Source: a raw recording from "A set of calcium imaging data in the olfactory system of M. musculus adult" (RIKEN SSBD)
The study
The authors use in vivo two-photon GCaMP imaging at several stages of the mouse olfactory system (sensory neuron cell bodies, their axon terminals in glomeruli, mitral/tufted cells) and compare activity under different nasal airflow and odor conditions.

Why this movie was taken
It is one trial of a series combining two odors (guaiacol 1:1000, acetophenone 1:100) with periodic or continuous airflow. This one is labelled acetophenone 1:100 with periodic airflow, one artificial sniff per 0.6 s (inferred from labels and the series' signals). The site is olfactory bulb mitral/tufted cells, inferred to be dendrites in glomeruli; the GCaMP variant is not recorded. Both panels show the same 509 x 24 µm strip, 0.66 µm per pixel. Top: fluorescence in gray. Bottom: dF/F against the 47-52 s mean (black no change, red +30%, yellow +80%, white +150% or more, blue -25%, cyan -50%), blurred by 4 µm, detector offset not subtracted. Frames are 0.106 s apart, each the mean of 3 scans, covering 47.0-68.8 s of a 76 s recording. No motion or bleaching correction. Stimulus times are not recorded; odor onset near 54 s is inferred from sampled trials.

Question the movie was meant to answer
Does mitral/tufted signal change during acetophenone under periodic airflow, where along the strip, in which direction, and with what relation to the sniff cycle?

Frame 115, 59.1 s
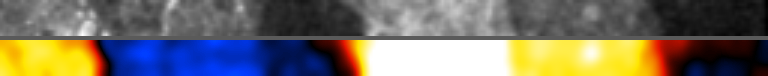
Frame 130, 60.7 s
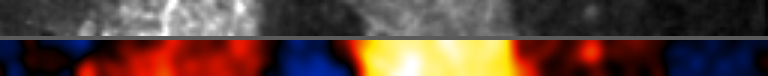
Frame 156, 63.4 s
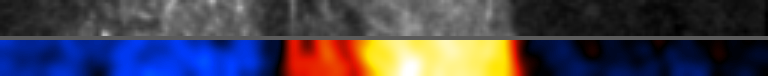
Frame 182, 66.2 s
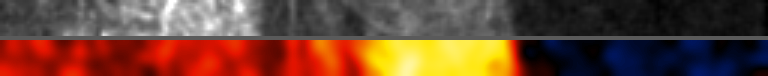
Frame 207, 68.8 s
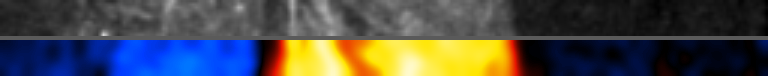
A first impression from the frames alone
A second, delayed response appears about 2 s after odor drive ends and grows sniff by sniff. Seen: this patch responds to the first odor sniffs, fades to slightly below baseline, stays there until about 62.2 s, then climbs from +14% at 62.9 s to peaks of about +93-102% by 68 s. The late peaks exceed its on-response of about +85%. By the notes it repeats in a second trial but not with continuous airflow. Inference: simple decay of retained odorant predicts a shrinking response, so growth needs something more, such as receptors or synapses recovering from adaptation, slow loss of inhibition, or use-dependent excitation. A high-concentration block of receptor firing that lifts as odorant washes out would explain the on-fade-off order and is testable. The movie ends before its decline.

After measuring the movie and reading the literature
A smell response returns and grows after odor
A small patch of the mouse olfactory bulb responds briefly to acetophenone and falls silent while the odor pulses continue; about two to three seconds after they stop it begins responding to each artificial sniff again, growing over several sniffs to about its first strength, in both periodic-airflow trials.

First, what cannot be tested: no sensory axons, lower doses, odor or airflow traces, paused sniffs or frames after 68.8 s are available. The cause is therefore inferred.

Seen: in 2 of 2 acetophenone periodic trials the patch fires at odor onset (+74, +72%), is silent by 57-62 s while its neighbours still follow the odor pulses, and then regrows with the sniffs to +86 and +82%. The late maximum slightly exceeds the first, and in movie 139 growth has levelled by about 65.8 s. The second trial repeats the spatial pattern (r = 0.99) but 1.5 s later. Drift, saturation, spill-over, averaging and the baseline choice do not produce this.

How general is it? An unselected scan of the strip found three region-odor pairs whose on-response fades under periodic airflow. Two regrow: this patch, and 0-56 um with guaiacol, each in 2 of 2 trials. The third, 448-509 um with acetophenone, does not. Fading is thus not sufficient. With continuous airflow neither regrows. The guaiacol case is a fair comparison, because that region had gone silent; the acetophenone one is not, because the patch kept responding during odor (+97%).

Timing divides the two cases. The patch's late peaks trail the dense glomerulus by 0.28-0.29 s in a 0.598 s sniff, whereas under guaiacol the same patch was in step. The 0-56 um regrowth is in step with ordinary airflow responses, so it may be an overshooting airflow response and a different process.

I favour an overdriven or adapted sensory input returning as retained odorant clears. Retained drive is visible in neighbours, incomplete clearance after artificial sniffs is recognized, and strong odor makes input to sensitive glomeruli adapt. The phase shift and the non-regrowing region count against a simple form of this. Release from inhibition is the main rival; the dense neighbour is an unlikely source, because it has recovered and is steady while the patch grows, but other glomeruli could act. Facilitation with sniff number cannot be separated from time.

The nearest result that I opened, PMC8059884, shows the high-dose fading; OFF responses are known in juxtaglomerular cells and locust sensory neurons. Left as new is the delayed, growing return after silence, in one field. The source paper, probably Iwata et al. 2017, could not be read and may plot these traces. Axon-terminal imaging, a concentration series and a pause in sniffing after odor would decide.

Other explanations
1. Release from, or rebound after, circuit inhibition (about 25%). For: below-baseline silence; antiphase with the dense glomerulus; under guaiacol the 0-56 um region regrows as 345-435 um dies away. Against: the dense glomerulus regains its pre-odor modulation at about 60.7 s and stays flat while the patch grows, and the same modulation before odor gave the patch no antiphase response. Inhibition from other glomeruli, including outside the strip, is untested.
2. Facilitating or external-tufted-cell excitation growing with sniff count (about 15%). For: growth over sniffs, phase change, no regrowth with continuous flow. Against: 1.5 s difference between trials at the same sniff period. Sniff count and time cannot be separated.
3. Rising residual odor in the line or nose without neural block (about 12%). For: no odor trace exists; 250-335 um also shows a late-phase residual (lag -0.19 to -0.24 s), suggesting odor arriving at another time in the cycle. Against: no revival at 345-435 or 448-509 um, and 250-335 um declines; it does not explain silence during odor.
4. Drift, spill-over, bleaching or display artefact (under 3%): checks.

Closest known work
Nearest opened: PMC8059884, glutamate and calcium in mouse mitral/tufted dendrites. Same: on-responses become strongly adapting at high concentration in sensitive glomeruli; facilitation elsewhere. Left as new: silence followed by regrowth after odor offset, not found in the passages read.
PMC3578271 (opened): OFF calcium transients in mouse juxtaglomerular neurons, timed by odor offset. Same: offset response. Differs: cells, and no ON-silent-growing sequence in passages read.
PMC9925048 (opened): locust sensory neurons with offset responses that grow over pulse trains. Differs: insect; offset is immediate.
PMC6597857 (opened): artificial sniffs; small post-odor transients attributed to incomplete odor clearance. Differs: small, no prior silence.
PMC4672005, PMC3610170, PMC5890244, PMC7335155 opened: no matching regrowth in passages read. PMC3610170 reports apparent offset responses from sniff bursts; here the sniff period is fixed.

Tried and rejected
Generality: scan of 8 um bins found a fading region that does not regrow (448-509 um, acetophenone), so 'every on-fade region regrows' is rejected; I had implied it before. General antiphase: rejected, 1 of 2 regions. Continuous acetophenone as a matched control: rejected, patch still responded during odor.
Drift: stable segment 0-1 px, corr 0.97; the shift search fails at 180-345 um, where response changes the image. During odor (58 s) the 60-175 um segment correlates only 0.70-0.72, with apparent 2 px shifts; the odor itself changes that pattern, so small motion then is not excluded. Spill-over from the dense glomerulus: rejected by antiphase and weak 175-185 um signal. Part of the 230-240 um edge carries 250-335 um signal, so 190-230 um was used.
Processing: averaging 3 scans over 0.106 s limits phase precision but cannot create a multi-second rise present in grey and color panels; the 47-52 s baseline only rescales it; smoothing acts over micrometres; the excerpt hides the decline and pre-47 s history. A first phase fit at 0.6045 s drifted; replaced with 0.598 s.

